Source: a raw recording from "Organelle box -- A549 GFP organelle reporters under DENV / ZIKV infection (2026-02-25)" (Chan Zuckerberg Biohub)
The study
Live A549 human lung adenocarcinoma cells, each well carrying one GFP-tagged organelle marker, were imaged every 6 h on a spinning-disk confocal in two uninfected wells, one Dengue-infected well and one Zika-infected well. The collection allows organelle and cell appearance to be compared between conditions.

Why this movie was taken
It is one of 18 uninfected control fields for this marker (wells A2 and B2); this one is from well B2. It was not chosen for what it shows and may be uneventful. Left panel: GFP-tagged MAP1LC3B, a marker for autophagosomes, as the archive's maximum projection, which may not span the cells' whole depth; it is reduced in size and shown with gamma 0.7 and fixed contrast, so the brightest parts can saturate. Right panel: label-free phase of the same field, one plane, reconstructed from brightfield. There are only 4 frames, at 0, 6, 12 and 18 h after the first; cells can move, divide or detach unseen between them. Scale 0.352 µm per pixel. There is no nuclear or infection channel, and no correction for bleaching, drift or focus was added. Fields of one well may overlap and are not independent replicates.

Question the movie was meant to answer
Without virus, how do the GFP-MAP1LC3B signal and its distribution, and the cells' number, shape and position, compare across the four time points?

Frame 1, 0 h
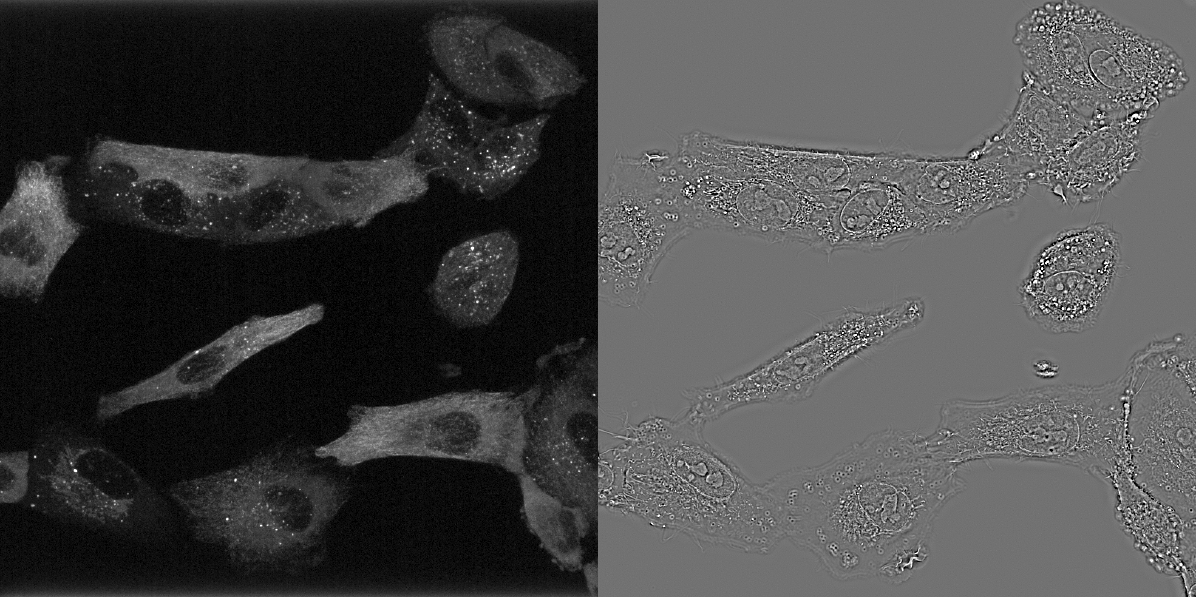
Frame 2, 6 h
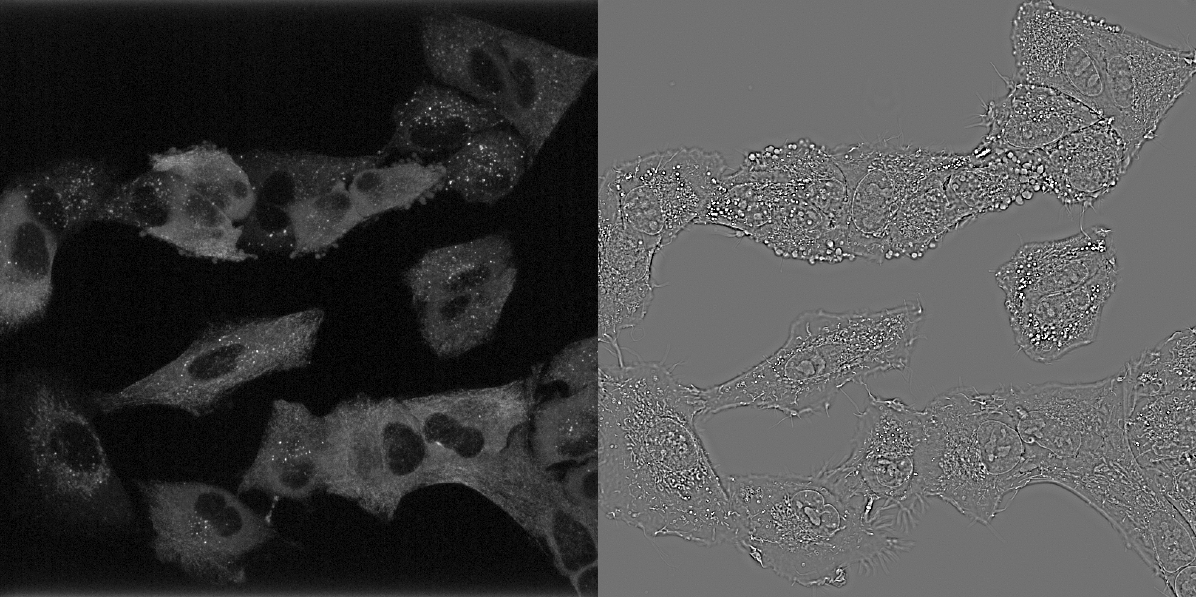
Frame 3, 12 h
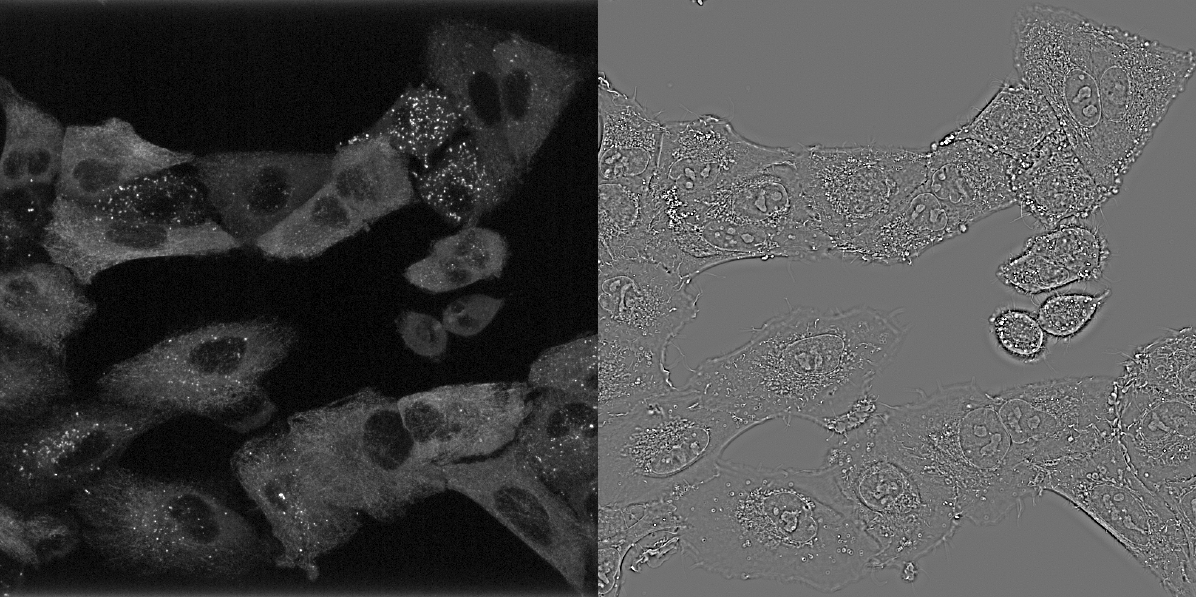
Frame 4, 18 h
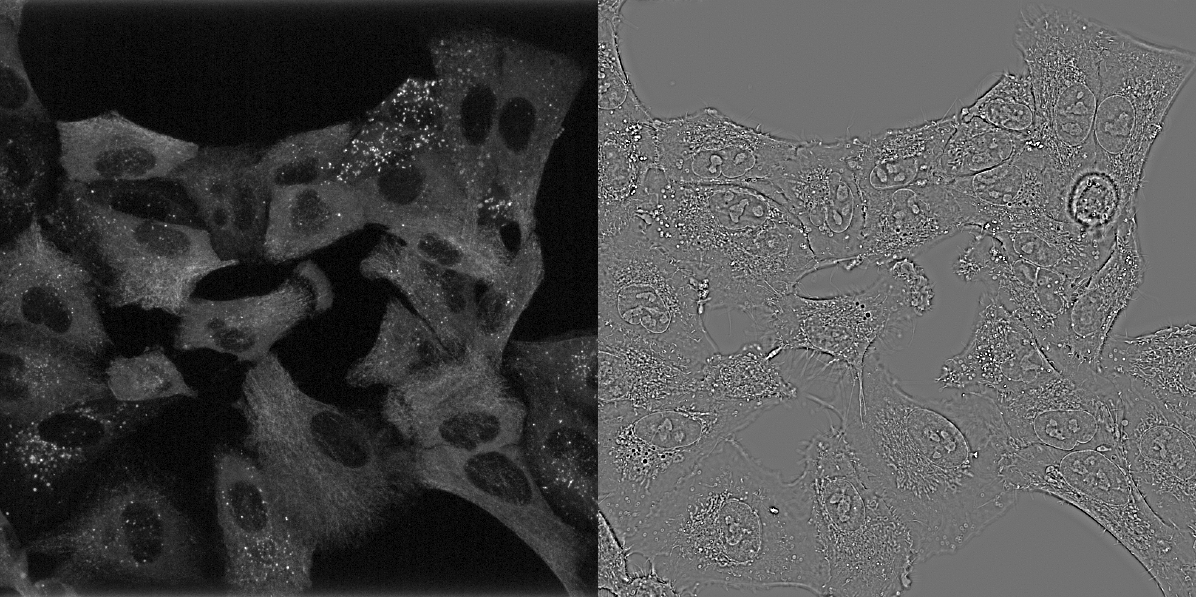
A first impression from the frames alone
Two adjacent cells become strongly LC3B-punctate together while touching neighbours stay diffuse. Seen: both cells carry moderate puncta at 0 and 6 h. At 12 h many brighter puncta fill their cytoplasm, and a similar patch remains at 18 h. The large topmost cells next to them stay diffuse, so a field-wide change in focus or exposure does not explain it. Known: a rise in puncta means more autophagosome formation or less lysosomal clearance and quenching. Inference: the two may be sisters sharing an autophagic or lysosomal state, or they may share a local stress such as crowding. Both also sit in the part of the island that was blebbed at 6 h.

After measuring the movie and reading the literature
One cell, perhaps two, gains autophagy dots
In uninfected lung cancer cells, one of two touching dot-rich cells clearly gained autophagy-marker dots by 12 hours, while its partner mostly recovered from a low 6-hour reading, so a shared switch is not shown.

The claim of a joint switch does not hold from the first frame: of the two touching cells, one clearly gains LC3B dots over 0 h. LC3B marks autophagosomes, but a brighter dotted cell may be making more, clearing fewer, or aggregating the protein; one GFP colour cannot tell.

What is seen: summed spot signal in the upper cell runs 49, 52, 170, 107 and in the lower 97, 55, 130, 137, with the 18 h match assumed. The topmost pair runs 35, 33, 32, 60. At 12 h both cells exceed every other sampled disc in the field.

The test the claim needed was whether other cells behave the same way. In ten cells followed by eye, the pair rank first and second for the 6-to-12 h rise, +100 and +42, which favours the first reader. From 0 to 12 h, however, the upper cell gains 95 and the lower only 11, while a distant cell gains 35. The lower cell's dim-spot count and outlined signal still rise somewhat over 0 h, so a small gain is possible. Bright spots outside the pair fall from 90 to 53 and return to 124 as cell area grows, although only some followed cells dip at 6 h.

Could the projection have made it? Not by gross defocus: spot width in the pair is similar at 6 and 12 h. A maximum projection of unknown depth could contribute, because the upper cell's diffuse level doubled and its outline shrank. Its spot signal rose more, about 3.3-fold, so I think this is partial.

Other movies: the lower cell's bright-spot density is reached in 5 of 5, the upper cell's is approached in 2 of 5. A joint rise was measured in one, DENV_8, and suggested in ZIKV_4 by eye; none was demonstrated in the three uninfected fields. With one well per virus I draw nothing on infection.

At 18 h two nuclei lie in the punctate patch and a rounded body overlies another cluster of dots. Which came from which cell cannot be told, so extrusion is untested.

My reading is ordinary cell-to-cell variation, about 70%, with shared lineage and projection depth as possible contributors. Crowding is weak because equally crowded neighbours stay diffuse. No paper comes with the record. The nearest work opened shows individual cells retaining GFP-positive LC3 puncta before starvation-induced extrusion, and that LC3 puncta can rise when autophagy fails. What remains new is one anecdotal pair. The z-stack, all 18 control fields, a tandem reporter and lineage tracking would decide it.

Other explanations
1. Shared lineage or lysosomal state (about 20% that it contributes; may coexist with the best explanation). FOR: touching since 0 h, both dim in diffuse GFP and punctate, ranks 1 and 2 for 6-to-12 h rise. AGAINST: no division seen; +95 versus +11 from 0 h; lineage untested.
2. Local stress, crowding or pre-extrusion accumulation (about 10%). FOR: wedged between spreading neighbours; a rounded body with puncta near the lower cell's place at 18 h. AGAINST: body's identity unknown; equally crowded topmost pair and bright strip cell stay diffuse; 6 h blebs are mainly on the strip cell; cell B, in a sparser place, also rises.
3. Projection depth or cell thickness (about 15% as main cause; a partial contribution is likely for the upper cell). FOR: maximum projection of unknown depth; its diffuse level doubles (44 to 90) and total GFP rises as its outline shrinks 654 to 498 µm2 from 6 to 12 h; the upper cell's dots lie over its nucleus at 12 h. AGAINST: spot signal rises about 3.3x, more than diffuse; spot width is similar; topmost pair flat.
4. Saturation or display scaling: under 2%.

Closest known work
Nearest opened: PMC13621968, preprint (passages): cells about to be extruded under starvation keep GFP-positive LC3 puncta while background cells shift to red. Same: individual cells differ from neighbours in LC3 puncta. Differs: starved confluent epithelium, tandem reporter, extrusion observed. Left as new here: at most one anecdotal uninfected A549 pair, without shown synchrony or fate.
PMC6625982 (passages): LC3-positive structures increase when autophagy is impaired, including unlipidated LC3 with p62. Same: more puncta does not identify more autophagy. Differs: knockouts and knockdowns, HeLa, no neighbour analysis.
PMC8534269 (passages): LC3 compartments followed over 120 min in single migrating cells. Differs: micropatterns, no neighbour pairs.
PMC4511643 (passages): contact-dependent cell competition in cell lines; the passages returned do not treat LC3.
PMC6063886 (abstract only, not opened): contact inhibition impairs autophagosome formation; runs opposite to crowding as a cause.
Searches on sister or neighbour similarity and heterogeneity gave no direct match; a keyword search is not proof of absence.

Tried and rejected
Gross defocus as sole cause: rejected by stable spot widths and flat topmost-pair signal over 0-12 h. Saturation: rejected. Shrinkage alone: rejected for the upper cell, since spot signal rises about 3.3x while its area falls by about a quarter; thickness and projection depth not rejected. Low-threshold disc counts picked up tubular texture in bright cells; replaced by bright spots on dim background. My earlier statement that all 5 other movies match the main pair was too wide: 5 of 5 match the lower cell, 2 of 5 come near the upper. Tracking to 18 h: unsettled. Followed cells in a check were matched by eye and nuclei may be mismatched, especially C and F; discs cover only part of each cell.

